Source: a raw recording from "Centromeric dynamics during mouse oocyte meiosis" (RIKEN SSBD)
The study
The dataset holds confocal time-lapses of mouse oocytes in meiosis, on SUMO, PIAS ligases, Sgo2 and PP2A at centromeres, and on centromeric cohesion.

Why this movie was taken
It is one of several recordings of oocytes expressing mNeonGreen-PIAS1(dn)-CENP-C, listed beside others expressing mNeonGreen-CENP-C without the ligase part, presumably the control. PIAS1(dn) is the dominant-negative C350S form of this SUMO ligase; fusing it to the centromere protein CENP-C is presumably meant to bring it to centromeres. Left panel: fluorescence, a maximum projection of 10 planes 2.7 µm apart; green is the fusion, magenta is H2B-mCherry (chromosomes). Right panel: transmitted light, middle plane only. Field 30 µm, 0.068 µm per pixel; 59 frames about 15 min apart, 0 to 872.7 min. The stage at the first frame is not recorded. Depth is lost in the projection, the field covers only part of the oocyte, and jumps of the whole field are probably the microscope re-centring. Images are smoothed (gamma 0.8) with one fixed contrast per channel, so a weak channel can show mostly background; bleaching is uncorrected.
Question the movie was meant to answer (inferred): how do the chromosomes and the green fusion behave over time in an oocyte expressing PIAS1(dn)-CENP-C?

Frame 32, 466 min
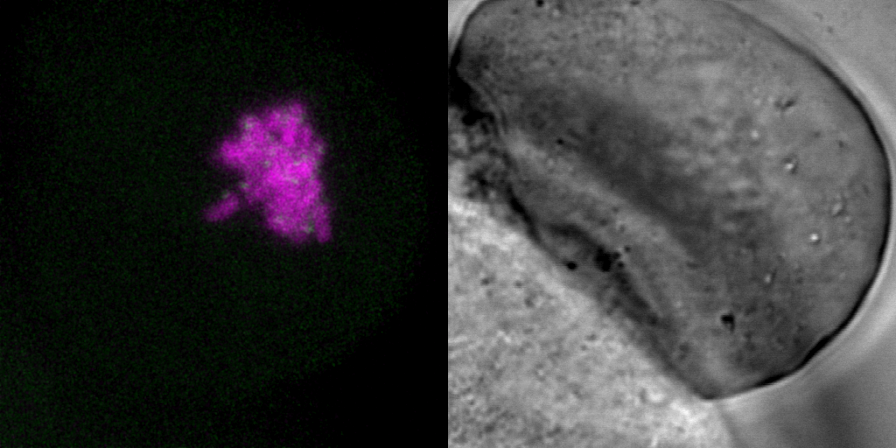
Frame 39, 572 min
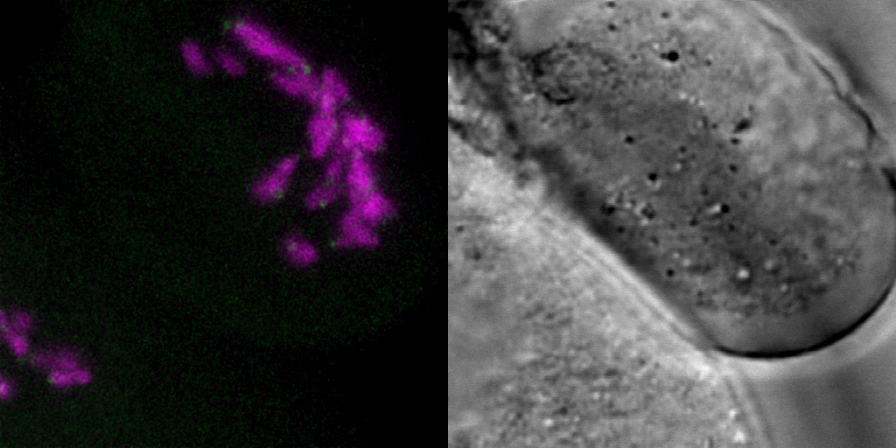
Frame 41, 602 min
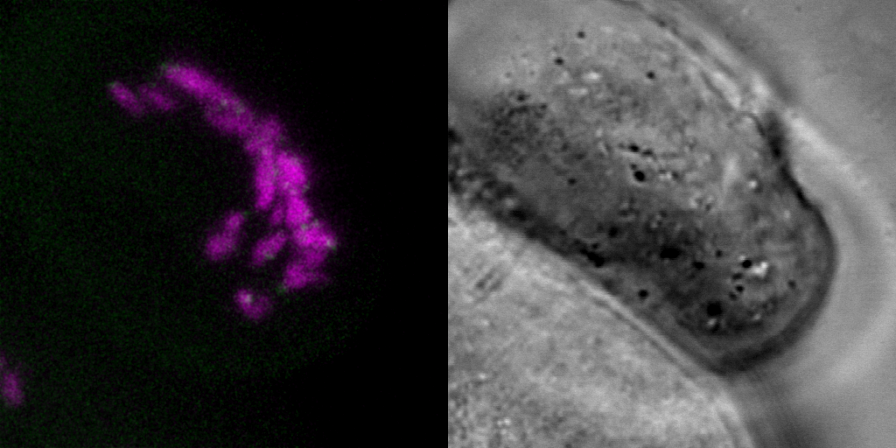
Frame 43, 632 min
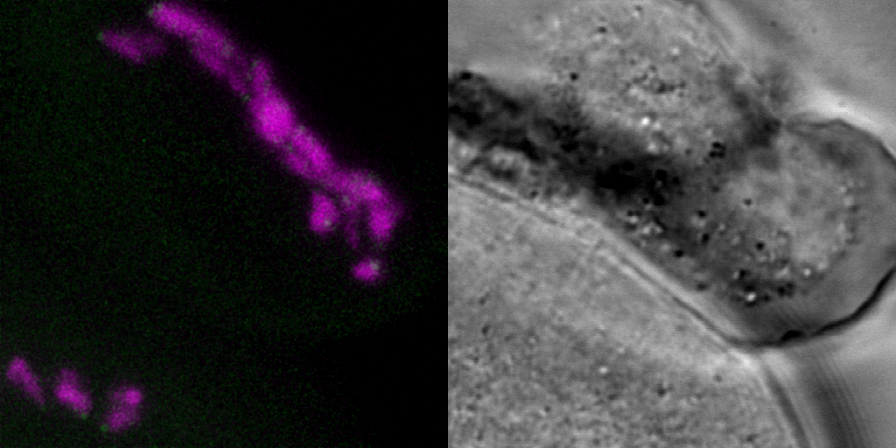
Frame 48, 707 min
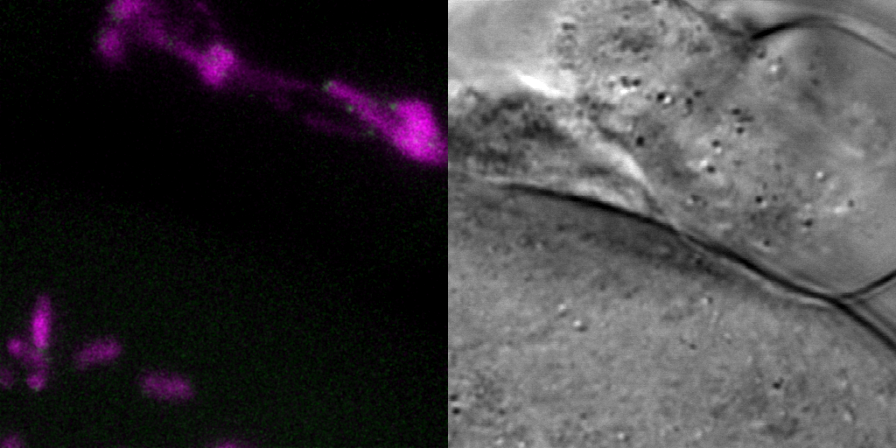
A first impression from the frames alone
Oocyte chromosomes scatter after a successful meiosis I, in more pieces than intact sister pairs allow. Seen: a partial ring at 451 min is several separate bodies by 572 min and about a dozen spread over at least 18 by 13 µm at 662-677 min. At 858-873 min about 24-29 bodies are distinguishable, many short and simple. Known: an equal first division with sisters kept paired leaves 20 bodies. Inference: centromeric cohesion fails at or after anaphase I, between telophase and about 572 min, not before, because bivalents stretched and divided in an orderly way. The loss would then belong to the meiosis I-II transition, a window where SUMO at centromeres could protect residual cohesin or Sgo2/PP2A. A bad spindle with unequal segregation could give part of this.

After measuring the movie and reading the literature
Sister chromatids probably part after first egg division
In 4 of 4 mouse eggs carrying a blocked SUMO enzyme at their centromeres, the chromosomes scattered within about three hours of the first division, and in the clearest egg there were more and smaller pieces than joined sister pairs would give; no control egg that had divided could be compared.

What cannot be tested comes first. Neither CENP-C control opened (L15, L20) left metaphase I, two more could not be opened, and there is no cohesin label. These movies therefore cannot show that the ligase-dead fusion is the cause, or when cohesin was lost.

A normal first division separates homologues and leaves 20 joined sister pairs in the egg. The reader saw scattered pieces, apparently more than 20, and inferred that sister cohesion fails after anaphase I.

The scatter is real. In this oocyte compact sets at 436 min become separate bodies by 572-587 min, and the same happened in 4 of 4 PIAS1(dn)-CENP-C oocytes. The excess number is weaker here. The count is 25-31 at frame 58 and 22-25 at frame 59, but 16-25 at frame 57, and the method that returns 19-22 on spread bivalents ranges from 14 to 29 on crowded ones. L22 gives 14-26, no clear excess. Bodies have about half the area of bivalents, which intact pairs could also give.

The case for single chromatids rests on one oocyte, L12, whose set is spread and wholly in view. Each body holds a share of the chromatin that implies 32-36 pieces in 8 of 8 frames, where the same test gives 18-24 on L11 bivalents. About half of the clean body observations (52 of 109) have one centromere focus, against 7 of 70 for bivalents; 29 of 109 have two, so some pairs may persist. Unequal segregation or a bad spindle does not readily give this. The maximum projection can hide or merge bodies and split broad ones, so it could have produced the small excess in the main movie; it is unlikely to have produced L12's mass and foci result together.

Timing is inferred. In L11, L12 and L22 the sets part as coherent masses and disperse about 80-105 min later, which argues against complete loss at anaphase onset. Lagging bodies in L22 show that anaphase was not perfect, and unlinked sisters may travel together.

It is not new. The dataset very probably belongs to Ding et al. 2018, titled for a post-anaphase SUMO pathway that maintains centromeric cohesion through the meiosis I-II transition. I could not open it. PMC12436617, the nearest paper opened, reports that SUMO and PIAS are needed for pericentromeric cohesin after anaphase I, with the targets unknown. The reader's inference agrees with that published claim; the movies add no established new point.

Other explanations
1. Unequal segregation leaving more than 20 intact pairs: about 5%. Laggards in L22 give it some ground; L12's excess of one-focus, small-mass bodies speaks against it. Not excluded in the main movie or L22.
2. Projection and segmentation error creating the excess: about 5% for L12, about 30% for the numerical excess in the main movie, because crowded L20 bivalents reach 29.
3. Cohesion already lost at anaphase I onset (failed Sgo2 protection): about 20%. Coherent masses before dispersal speak against complete early loss, but unlinked sisters could travel together.
4. Scatter of intact pairs from a bad spindle: about 7%. Explains scatter in 4 of 4 and fits the area data; does not explain L12 mass and foci.
5. General effect of CENP-C overexpression, injection or imaging: about 12%. Untestable, since 0 of 2 opened controls divided.
The rivals overlap and are not meant to sum to 100%.

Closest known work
Closest overall: Ding et al. 2018 (not opened, no PMC id found): apparently the same experiment and claim.
Nearest opened: PMC12436617 (passages read): same stage and same outcome, single sister chromatids in mouse oocytes after meiosis I, and reports Ding's SUMO/PIAS result; differs because its own cause is separase that escapes cyclin B1 inhibition.
PMC9858517 (passages read): single chromatids scatter in mouse eggs after Rec8 degradation, more with actin disrupted; same appearance, but in metaphase II arrest and without SUMO.
PMC8094117 (passage read): SUMO on yeast shugoshin; different organism.
PMC8629431 (passages read): loss of pericentromeric protection after meiosis I; different manipulation.
PMC5612927 (search abstract only): Mps1/Sgo2 protection failure in meiosis I.
Left as new: nothing established.

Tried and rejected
LoG peaks: 37-72 on about 20 L11 bivalents, so over-splitting; its 30-42 on L12 at the two larger scales in frames 31-39 is not used as evidence. Global-threshold watershed: 9-23 after anaphase at most settings, i.e. no excess, because neighbours merge visibly. Green foci count and spacing: no clean difference, false foci outside chromatin 7-20 in L12 and 56 in main. Area: halving does not separate pairs from single chromatids. Mass fraction: works on spread L11 bivalents, fails on crowded L20 ones (26-48), so used only for L12. Fifth-plus control movie refused.

